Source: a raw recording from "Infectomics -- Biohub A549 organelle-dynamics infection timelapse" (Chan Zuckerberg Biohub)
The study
Live A549 human lung adenocarcinoma cells carrying fluorescent organelle reporters are filmed on Mantis, a combined label-free and light-sheet microscope, with or without virus. With this marker pair the record lists uninfected control (well C3, 9 fields) and dengue virus at MOI 5 (well B4, 9 fields).

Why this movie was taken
It is one uninfected control field (no virus or vehicle added) of a collection made to compare organelle dynamics between conditions; it was not chosen for what it shows. Top panel: fluorescence, green = H2B (nucleus), magenta = CAAX (plasma membrane). Bottom panel: label-free phase of the same field, one plane. No channel reports infection. 44 frames, 27.9 min apart, from 4.5 to 24.5 h after the plate's other wells were infected (taking the archive's 'hours post perturbation' as the first frame). 0.201 µm per pixel. Fluorescence is a projection that may not span the cells' whole depth, shown at fixed contrast with gamma 0.7; the brightest parts can saturate. Bleaching, drift and focus are not corrected. Fields of one well can overlap, so they are not independent replicates.

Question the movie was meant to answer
How do the nuclei, plasma membranes, shape, position and number of uninfected A549 cells behave over about 20 h, as a reference for the infected wells?

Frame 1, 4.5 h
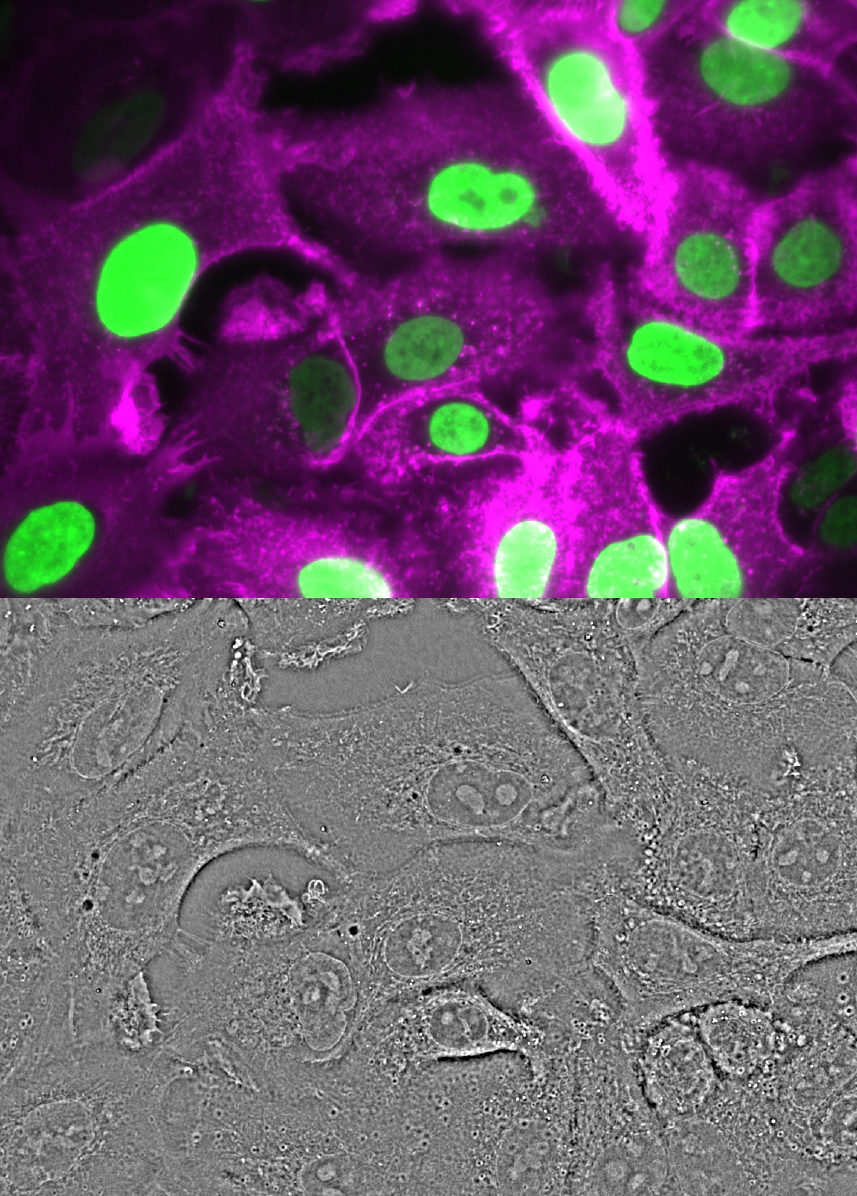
These are A549 cells, a lung adenocarcinoma line resembling alveolar type II epithelium, growing as a flat, nearly confluent sheet. H2B is built into nucleosomes, so it reports chromatin and would reveal condensation, division or nuclear breakdown. The CAAX tag is lipid-modified and anchors in the inner leaflet of the plasma membrane, tracing edges, protrusions and contacts; some also normally enters endosomes, probably the puncta around several nuclei. With no virus here, the movie tests how much migration, division and death the sheet shows by itself, the baseline for judging dengue effects.

At 4.5 h the cells are in interphase: most nuclei are smooth ovals whose nucleoli stand out in phase. Where H2B is not saturated, as in the dimmer nuclei, chromatin is dispersed and nucleoli exclude it; the brightest nuclei, including the large left-hand one, are clipped, so their texture cannot be read. No mitotic figure is visible. One nucleus is bilobed with a faint H2B-positive bleb or micronucleus beside it, plausible in a chromosomally unstable line. Most cells are broadly spread, but a few are narrow and membrane-bright, probably thicker or higher-expressing. Reporter levels vary widely, and two small, granular cells pressed together in phase lack nearly all signal, so they have probably lost or silenced both reporters. Fluorescence alone would therefore undercount cells and make their site look empty. True gaps remain near the upper edge and beside the large left-hand nucleus, leaving room for spreading.

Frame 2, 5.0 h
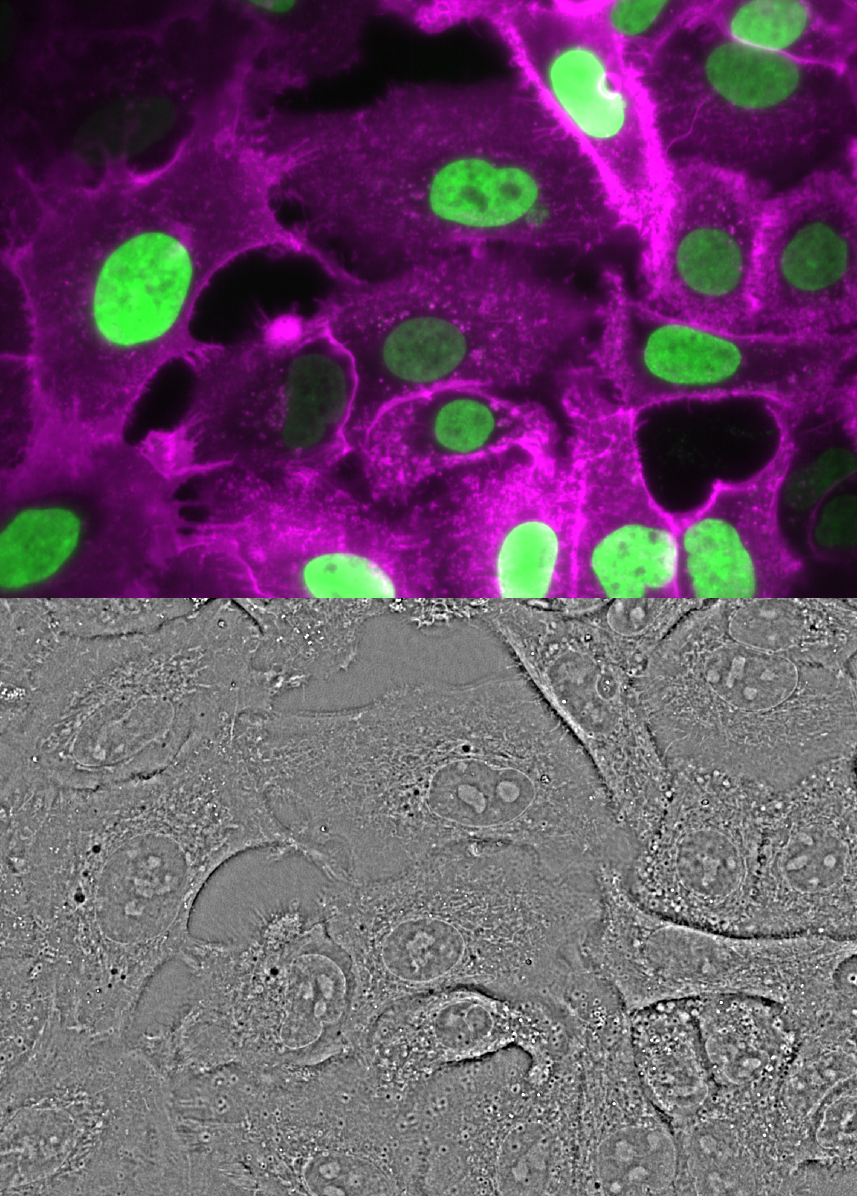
The sheet is remodelling its free edges without a net gain of ground: over 28 min the cell with the faint, folded nucleus withdraws much of its ruffled membrane from the gap beside the large left-hand nucleus. The broad CAAX-rich folds shrink to a compact knob with fine spikes, and a second ruffle nearby contracts to a small fan, leaving bare substrate that phase confirms. Failed lamellipodial adhesion followed by actomyosin retraction probably explains this. Thin membrane strands across small new gaps farther down look like retraction fibres or remaining attachments.

The reporter-poor pair stays granular but less rounded, with clear nuclei and nucleoli, which favours living cells with weak expression over dying ones; labelled neighbours tightly outline their site. In the elongated, membrane-bright cell, a round body now notches the nucleus, possibly a vacuole. Sharper chromatin texture in several dimmer nuclei probably reflects reduced saturation, not condensation. No division or death is visible.

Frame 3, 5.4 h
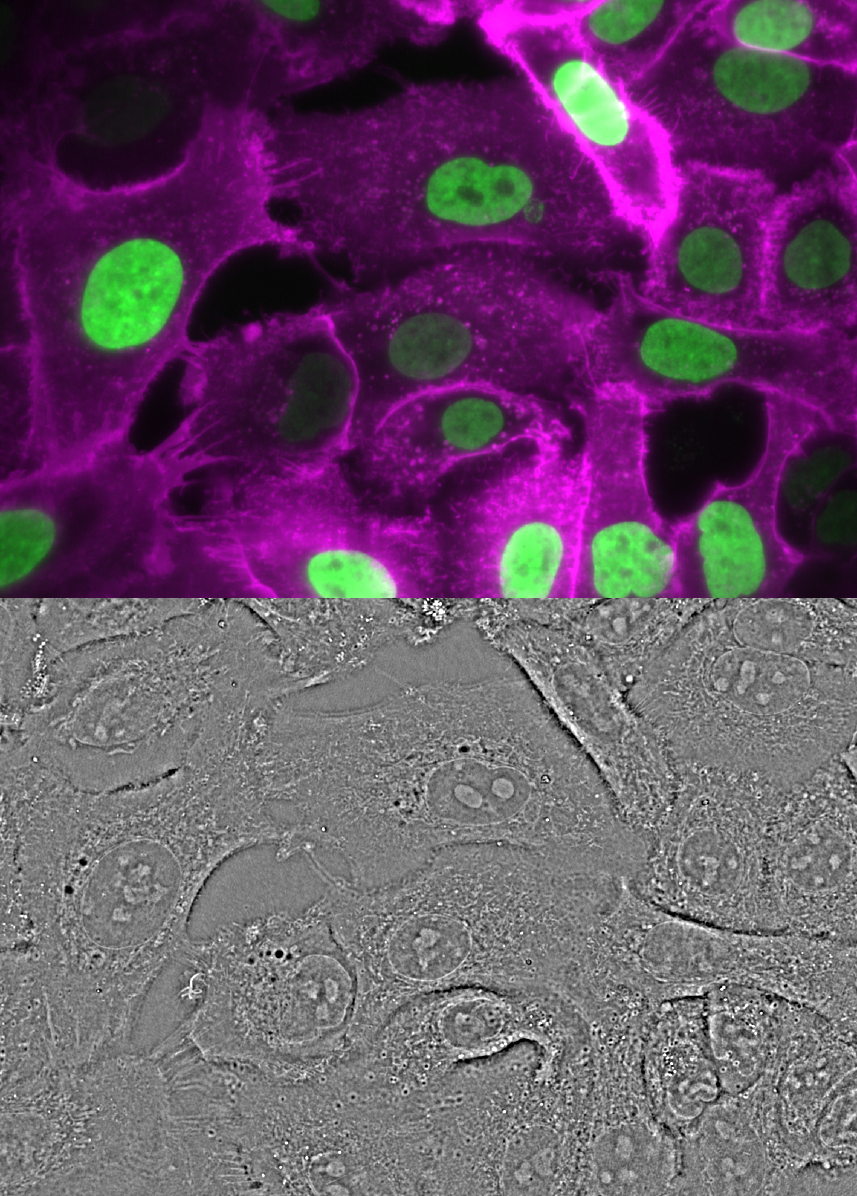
The cell with the faint, folded nucleus has nearly finished retracting beside the large left-hand nucleus: its CAAX-rich knob has dwindled from about 39 to 6 µm², leaving a small remnant on a tauter, angular margin with fine fibres toward its neighbours, while the bare gap holds steady at about 210 µm². This fits ruffles being pulled back and resorbed, with tension on the remaining adhesions. Nearby nuclei shift in different directions, so cells are jostling individually rather than the whole field drifting.

Above, the large cell's margin now outlines a weakly labelled crescent beside the faintest nucleus. Phase shows smooth, thin cytoplasm there, so it is probably a reporter-poor lamella, not bare substrate.

The membrane-bright cell has drawn in its lower end to a point, and its nuclear notch is gone, so that indentation was short-lived and reversible. The body beside the bilobed nucleus persists as a discrete rounded object, favouring a micronucleus. The reporter-poor pair changes shape and arrangement but keeps nuclei and nucleoli, suggesting both are alive. No division or death is visible.

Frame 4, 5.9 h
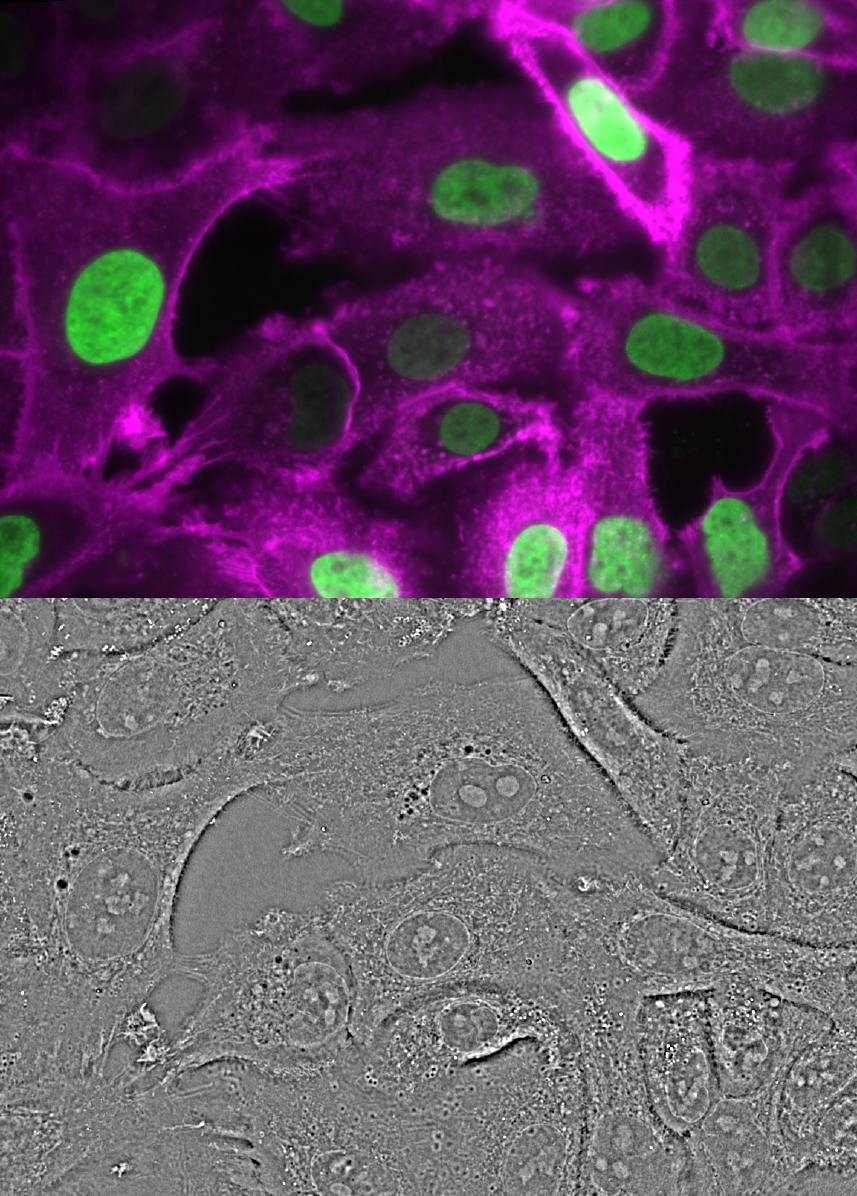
The large left-hand cell is pulling away from its neighbours, probably because actomyosin tension is exceeding the strength of its remaining contacts. Its nucleus shifts away from the gap while its free margin stretches into a smooth concave arc. The membrane strand crossing the gap is gone, and a small hole near the bilobed cell has merged with the main opening; phase confirms a wider patch of bare substrate. The cell still holds on at its upper corner, now drawn into a taper, and along its lower margin.

The neighbouring slit instead narrows. A new CAAX-rich tuft there, thick and irregular in phase, is probably a fresh ruffle of folded membrane, though its owner is unclear. Edges are thus advancing and retreating only micrometres apart.

The membrane-bright cell and its nucleus move together, suggesting migration rather than shape change alone. The reporter-poor pair lies side by side, with nuclei still visible. The micronucleus is less distinct, possibly from focus. No division or death is visible.

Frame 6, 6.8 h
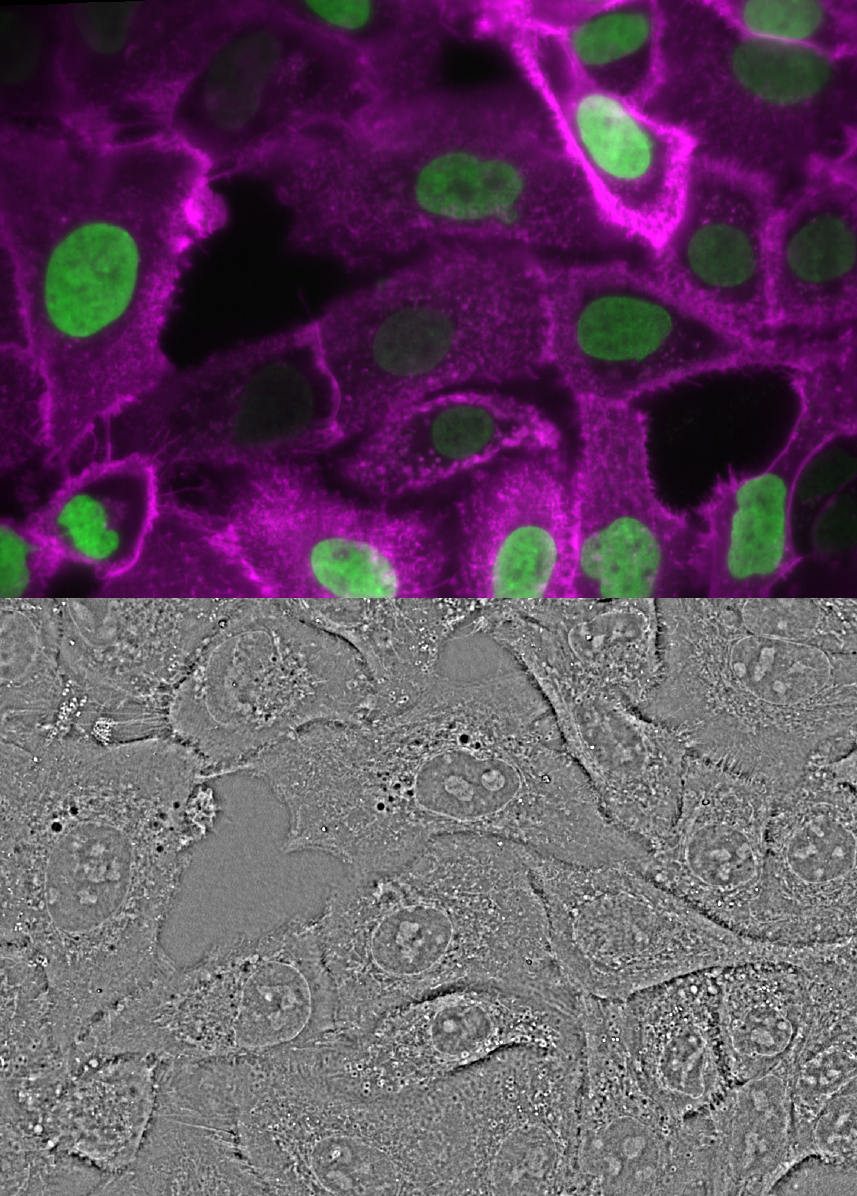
A cell at the lower left edge has gone through mitosis, the first division in this control sheet. Its nucleus was still in interphase at 5.9 h. By 6.4 h it had rounded up, with condensed chromosomes in a ragged plate and CAAX-positive retraction fibres keeping it tethered to its old footprint, which probably guide respreading, as in other cultured cells (PMC7614879). By 6.8 h a compact, lobed nucleus sits in a flattening cell. Another nucleus at the field edge, lying roughly across the former plate, is probably its sister, with bright membrane between them. Anaphase and cytokinesis fell between frames, so their completion is inferred. The lobes fit freshly reassembling chromatin.

The large left-hand cell starts to switch from retraction to protrusion: a small ruffle appears on its taut arc at 6.4 h, and by 6.8 h the margin is straighter and spiky with a fresh ruffle. The main opening nevertheless still widens, from about 480 to 610 µm², while the slit below it closes. Above, the cell with the faintest nucleus has left its crescent and is migrating rightward between its neighbours, its nucleus moving about 18 µm since 5.9 h. The membrane-bright cell is shorter and wider with a rounder, dimmer nucleus, suggesting flattening. The reporter-poor pair persists in phase; no death is visible.

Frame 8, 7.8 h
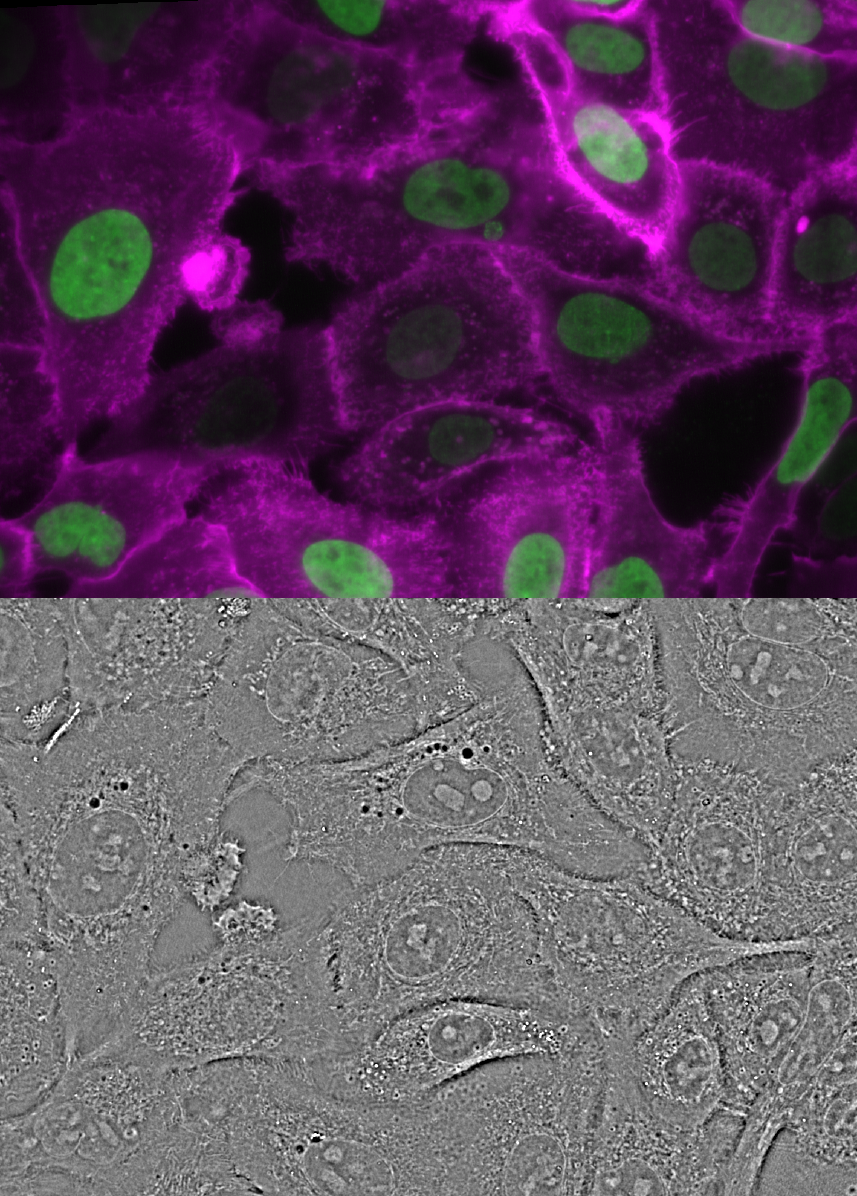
The cells around the large opening are now closing it by lamellipodial spreading, reversing the earlier retraction: bare substrate falls from about 610 to 260 µm² in an hour. The large left-hand cell advances along its free margin, and its ruffle relocates rather than simply growing: the CAAX-rich patch at its upper corner gives way by 7.3 h to one lower down, then to a dense, curled fold reaching into the gap at 7.8 h. The faint-nucleus cell below raises a second ruffle toward it, so the bare patch in phase is nearly split. Local actin assembly probably drives both; such curled ruffles can feed macropinocytosis, but no uptake is visible.

Above the opening, the cell with the faintest nucleus keeps crawling rightward, its nucleus covering about 15 µm more, so single cells can travel quickly through this crowded sheet.

The recently divided cell has flattened, and its lobed nucleus has expanded into a smoother bean, fitting chromatin decondensation in early G1; a bright CAAX wall separates it from the edge nucleus. The body beside the bilobed nucleus now stands apart as an H2B-positive sphere, strengthening the micronucleus reading. Near the right edge, a cell and its nucleus stretch into a spindle alongside the reporter-poor pair, which persists, probably squeezing past while migrating.

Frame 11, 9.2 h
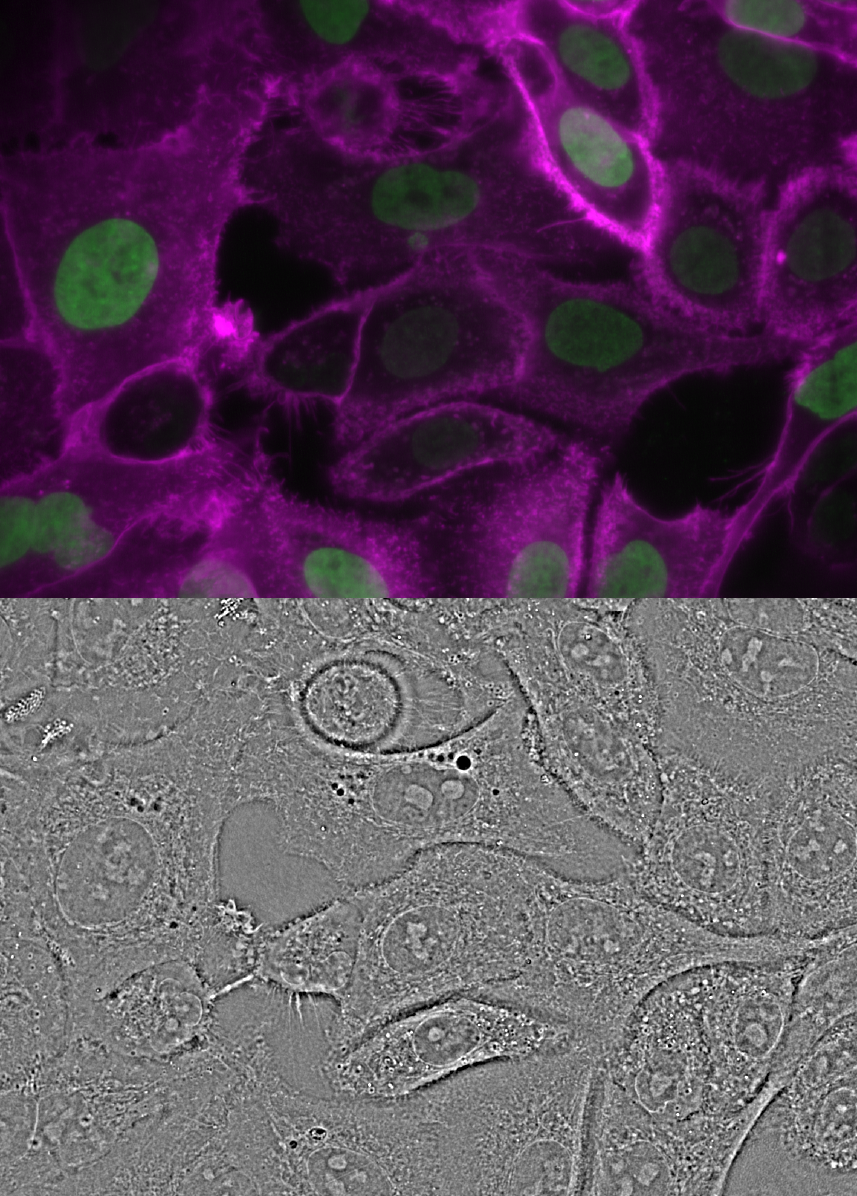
The faint-nucleus cell beside the large opening has divided, so this low-expressing cell is alive and cycling. By 8.2 h it has pulled in its lamella and rounded up, its faint H2B signal gathered into a compact mass and CAAX-positive retraction fibres radiating over its old footprint. By 8.7 h there are two blebbing daughters, and at 9.2 h they are flattening apart while a thin strand in phase still joins them, probably a midbody bridge awaiting abscission. One daughter presses against its right-hand neighbour. Rounding briefly reopened the gap to about 500 µm², and the respreading daughters now help halve it, so mitosis as well as migration sets gap size.

Above the bilobed nucleus, the migrating cell with the faintest nucleus, still spread at 8.7 h after moving roughly 50 µm in under three hours, is now spherical and tethered by fibres. Its dim H2B forms a narrow bar, fitting a metaphase plate seen edge-on, so migration gave way to division within a frame.

The CAAX wall between the lower-left sisters, present at 7.8 h, is absent from 8.2 h, and their nuclei now touch within one outline. Furrow regression is therefore possible, but a thin line still lies between them in phase, so overlap of two daughters is equally open. The micronucleus and reporter-poor pair persist.

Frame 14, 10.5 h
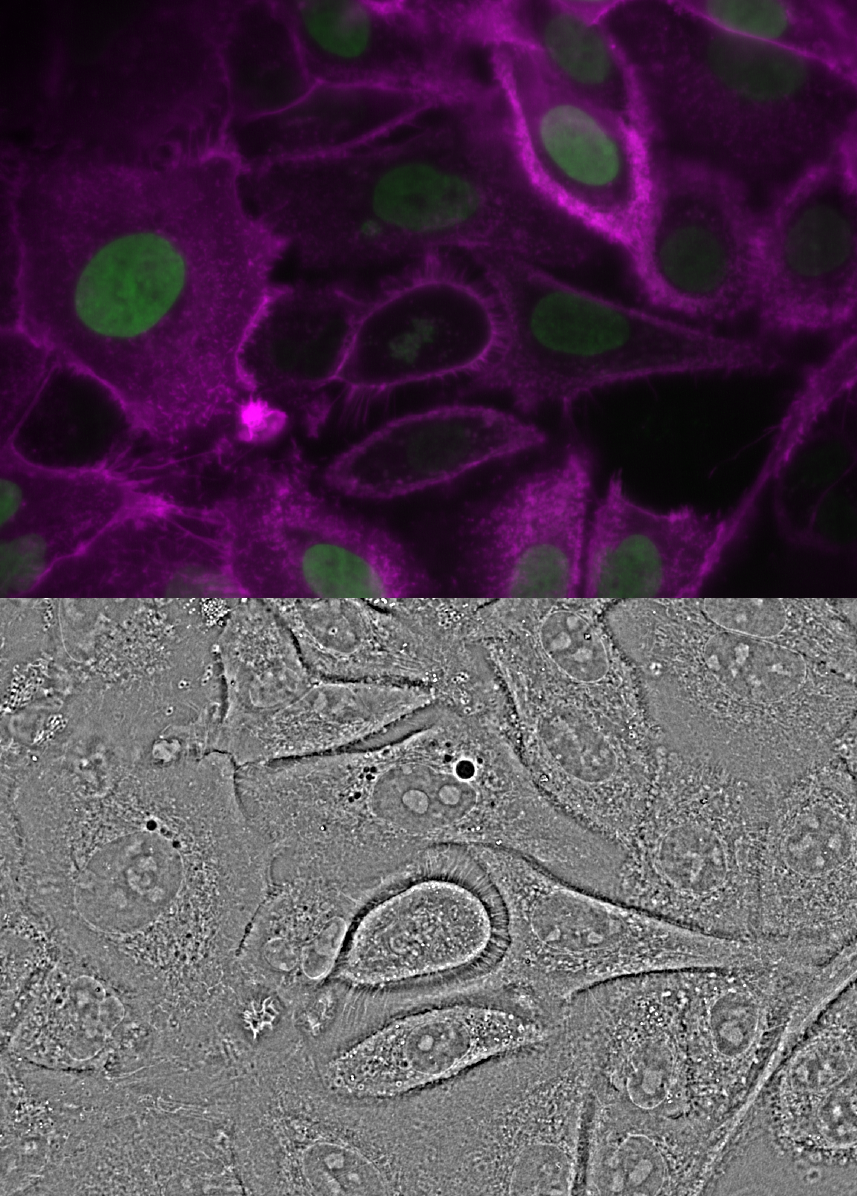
The cell above the bilobed nucleus completes division, confirming that its rounding was mitotic: it is two blebbing spheres by 9.6 h, flattens by 10.1 h and forms two angular, adjoining daughters by 10.5 h. Blebbing probably reflects cortical contractility outpacing membrane-cortex attachment before adhesions re-form.

A further cell, pressed against one of the earlier daughters, has now entered mitosis. At 10.1 h it was spread with an oval nucleus and nucleoli; by 10.5 h it has rounded inside a halo of retraction fibres, its H2B condensed into an irregular central cluster, probably prometaphase or early metaphase.

Meanwhile the large left-hand cell spreads between the earlier daughters, one moving away from the other. Their strand is gone by 9.6 h, fitting abscission, though rupture is possible. The right-hand daughter's nucleus re-forms with two lobes, its mother's having been folded, so it may inherit an irregular shape. This cell and its neighbours close the opening: only about 16 µm² of bare substrate remains at 9.6 h and virtually none at 10.5 h, so the remaining dark CAAX areas are reporter-poor lamella. The CAAX-rich ruffle peaks at 9.6 h, then a compact knob sits lower on the margin. No death is visible.

